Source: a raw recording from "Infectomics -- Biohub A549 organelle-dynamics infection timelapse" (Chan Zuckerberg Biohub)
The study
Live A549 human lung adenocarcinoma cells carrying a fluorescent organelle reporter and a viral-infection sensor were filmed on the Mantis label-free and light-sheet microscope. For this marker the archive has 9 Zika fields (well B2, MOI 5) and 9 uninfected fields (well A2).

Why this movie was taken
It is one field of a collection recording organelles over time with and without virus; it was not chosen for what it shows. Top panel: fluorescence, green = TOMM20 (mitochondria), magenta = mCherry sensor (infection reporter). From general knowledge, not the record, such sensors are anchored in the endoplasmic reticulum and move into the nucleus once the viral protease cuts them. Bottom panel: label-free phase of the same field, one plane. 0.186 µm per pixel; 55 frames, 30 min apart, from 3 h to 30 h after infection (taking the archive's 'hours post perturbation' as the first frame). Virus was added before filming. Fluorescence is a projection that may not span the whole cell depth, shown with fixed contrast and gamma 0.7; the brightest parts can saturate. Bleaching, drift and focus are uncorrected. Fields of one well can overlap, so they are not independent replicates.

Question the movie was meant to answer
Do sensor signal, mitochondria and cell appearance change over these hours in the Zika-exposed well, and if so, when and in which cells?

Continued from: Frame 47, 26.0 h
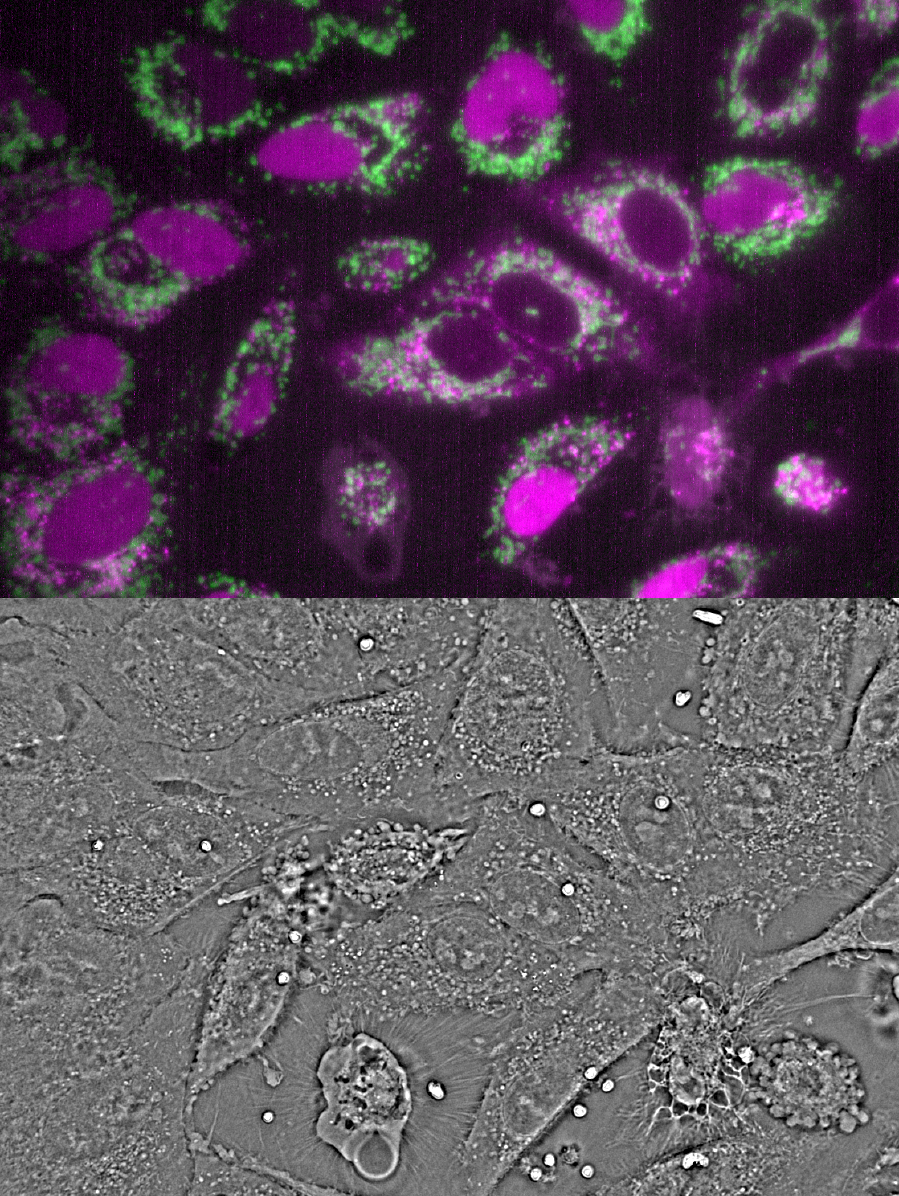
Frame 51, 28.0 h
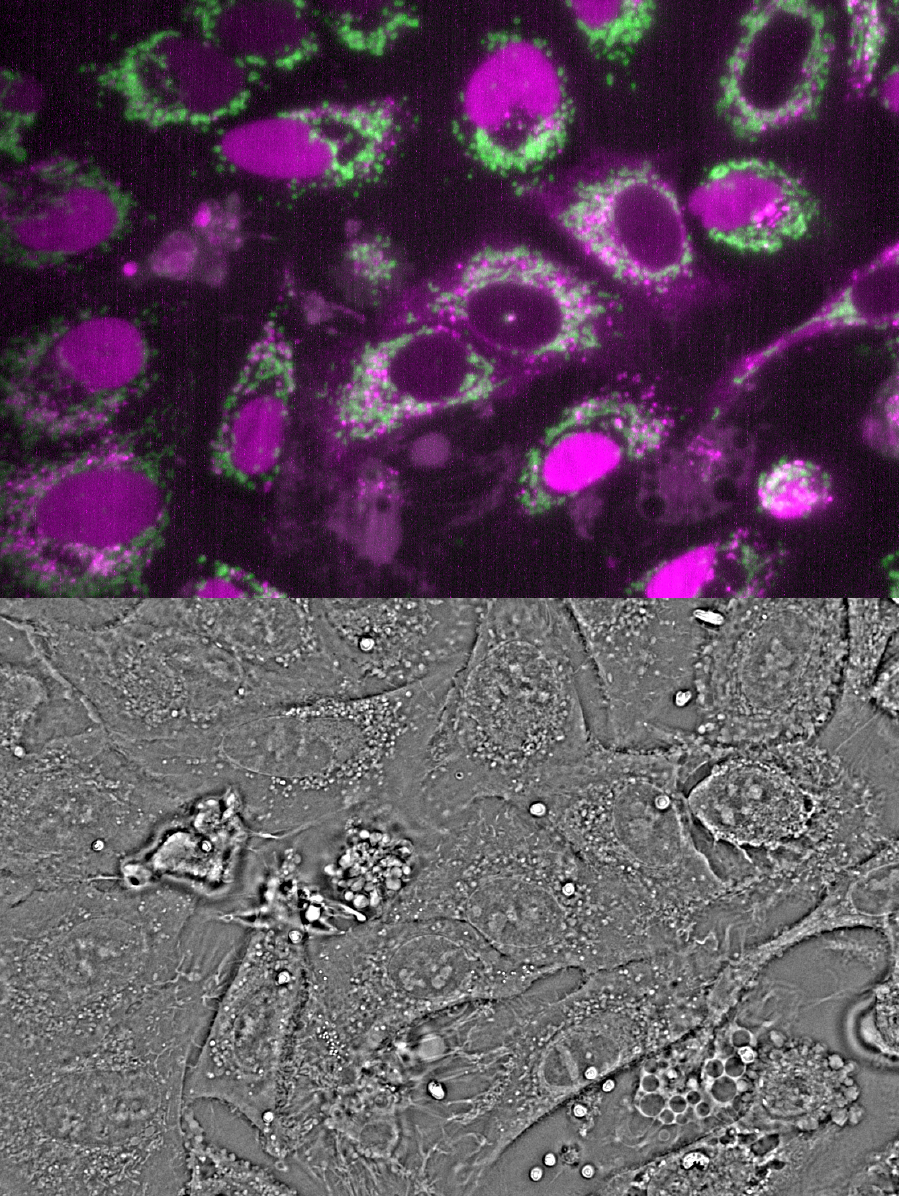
Death spreads to further sensor-positive cells and takes more than one form. The left-hand responder with the perinuclear hollow is flat at 26.0 h, but by 26.5 h it rounds up, mCherry fills the shrunken body and TOMM20 largely vanishes. By 27.0 h it splits into several mCherry-containing pieces, suggesting apoptosis-like fragmentation. The upper narrow cell likewise collapses from 27.0 h into a granular cluster with scant TOMM20, and blebbed debris lies where the edge cell's right-hand neighbour withdrew.

Other cells vacuolate instead. The heaped cell fades to a flat ghost, and round vacuoles enlarge in the elongated-nucleus remnant after its sensor has leaked, so those could be post-mortem. But in a bright responder at the lower margin, dark vacuoles appear beside the nucleus from 27.5 h while it stays spread and keeps its nuclear mCherry and mitochondria. There they precede death, as in the ER-derived vacuolation and paraptosis-like death described in other Zika-infected cells (PMC6971992).

The compact edge cell again shows a distinct bright nuclear area, so it had not died. The upper-right punctate responder pulls back from its neighbours from 27.0 h. The uppermost lower responder remains spread. The central-spot pair keeps dark nuclei and networked mitochondria, further tying death to sensor activation, although a dying cell's released factors could also contribute.

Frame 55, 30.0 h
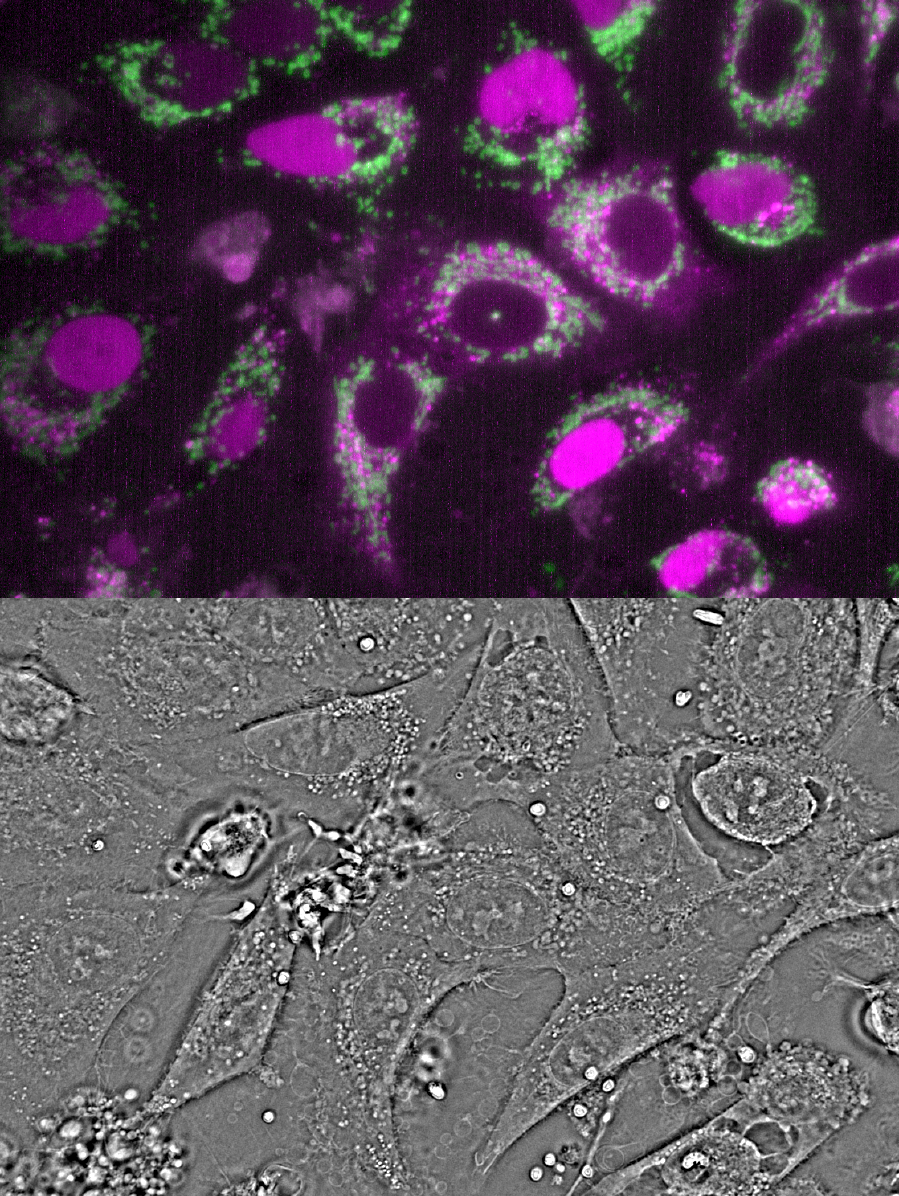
Death reaches two more cells, while survivors use the freed space. The granule-rich cell, a late responder, stays spread with its nucleus intact until 29.0 h, then withdraws within half an hour; by 30.0 h a blebbed cluster with small mCherry pieces lies nearby, probably its remains. At the left margin, a cell pulls in from 28.5 h and is rounded by 29.5 h, its mitochondria giving way to diffuse haze. Its nuclear mCherry was dim, so not every failing cell had an obvious sensor response.

In the lower-margin responder, vacuoles beside the nucleus merge and enlarge while the nucleus stays bright and the cell attached, so heavy vacuolation here precedes death by at least hours. The elongated-nucleus remnant's vacuoles collapse and the heaped cell's ghost fades, consistent with post-mortem breakdown. Into that space, the central-spot cell's lower partner extends a mitochondria-filled tail while keeping its nucleus dark, so it remains motile.

The punctate responder is compact and smoother-edged but retains nuclear mCherry and mitochondria, and several bright responders also survive. In responders, nuclear mCherry is now about two to three times the cytoplasmic level. In uninfected fields at the same hour it is about half, which supports attributing sensor activation to Zika, although each condition has only one well.

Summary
A549 cells carry an mCherry sensor that, if it behaves like similar reporters, is freed by Zika NS2B-NS3 protease and enters the nucleus. It would therefore report viral translation and protease activity, not entry. From 3 to 9 h the sheet behaved as ordinary epithelium: nuclei stayed mostly dim, mitochondria were remodelled around them, and at least five cells divided. Nuclear mCherry began to rise at about 9 h in a few cells, credibly by 10.5 h, then spread and deepened. By 22 h most nuclei were bright, with later onset in some cells (the granule-rich cell after 15 h), and signal kept rising in survivors.

TOMM20 networks persisted for hours in responders. From about 18.5 to 24.5 h, mitochondria in some were displaced around perinuclear hollows, and nuclei became indented. From 25 h, several sensor-positive cells contracted, blebbed, fragmented or leaked mCherry and died, and deaths continued to 30 h. One bright responder filled with vacuoles while still attached. Other bright responders survived, as did a few spread, dark-nucleus cells, one of which extended into vacated space.

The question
Yes for sensor and cell appearance, only partly for mitochondria. Nuclei are dim at 3 and 6.5 h, selectively bright by 11.5 h, and mostly bright at 22 h. At 30 h nuclear mCherry is about 1.8-3.5 times cytoplasmic in responders here and in a second Zika field, but 0.3-0.6 in three uninfected fields and 0.4 in this field's dark-nucleus cells. Cytoplasmic mCherry rises in uninfected cells too, so nuclear location, not brightness, is the evidence. Cell appearance changes later, with blebbing prominent by 22 h and death from 25 to 30 h, mainly in sensor-positive cells; two uninfected fields followed to 30 h stay intact sheets. This supports a Zika effect, limited by one well per condition.

Mitochondria give a weaker answer. Displacement around hollows appears in some responders. TOMM20 brightness falls by roughly 40-50% by 15 h with or without virus, so it probably reflects bleaching or imaging. A simple field-wide measure of mitochondrial length did not separate Zika from uninfected fields, though it could miss changes in single cells.

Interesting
1. Dark nuclei do not simply follow lineage. The central pair, apparently sisters born at 5 h, both stay dark and alive to 30 h. The edge pair, also born then, diverges: one stays dark while its sister, the punctate cell, responds after 15 h. Escape from infection, resistance or delayed replication could explain this; all three have cytoplasmic sensor, unlike some sensor-poor dark cells. I am moderately sure of the lineages and unsure of the cause. Staining for viral RNA and NS3 would test it.

2. Perinuclear hollows ringed by mitochondria form before death in some responders and indent nuclei (22-24.5 h). In Zika-infected A549 cells, replication vesicles cluster at the centrosome on one side of the nucleus (PMC13288479), a good candidate. Later vacuoles in a living responder resemble the ER-derived vacuolation of paraptosis-like death (PMC6971992). I am confident of both structures, but not of their identity. Double-stranded RNA, NS4B, ER and Golgi markers, or correlative electron microscopy, would test it.

3. I saw no clear division after the probable one at 13.5-14 h. Two uninfected fields keep dividing to about 24 h, and a second Zika field shows divisions at 15-16.5 h, in cells without clear nuclear sensor. Infection-linked arrest is therefore plausible, but confidence is low because one field has few divisions. Counting mitoses by sensor state in both wells, with a cell-cycle reporter, would help.

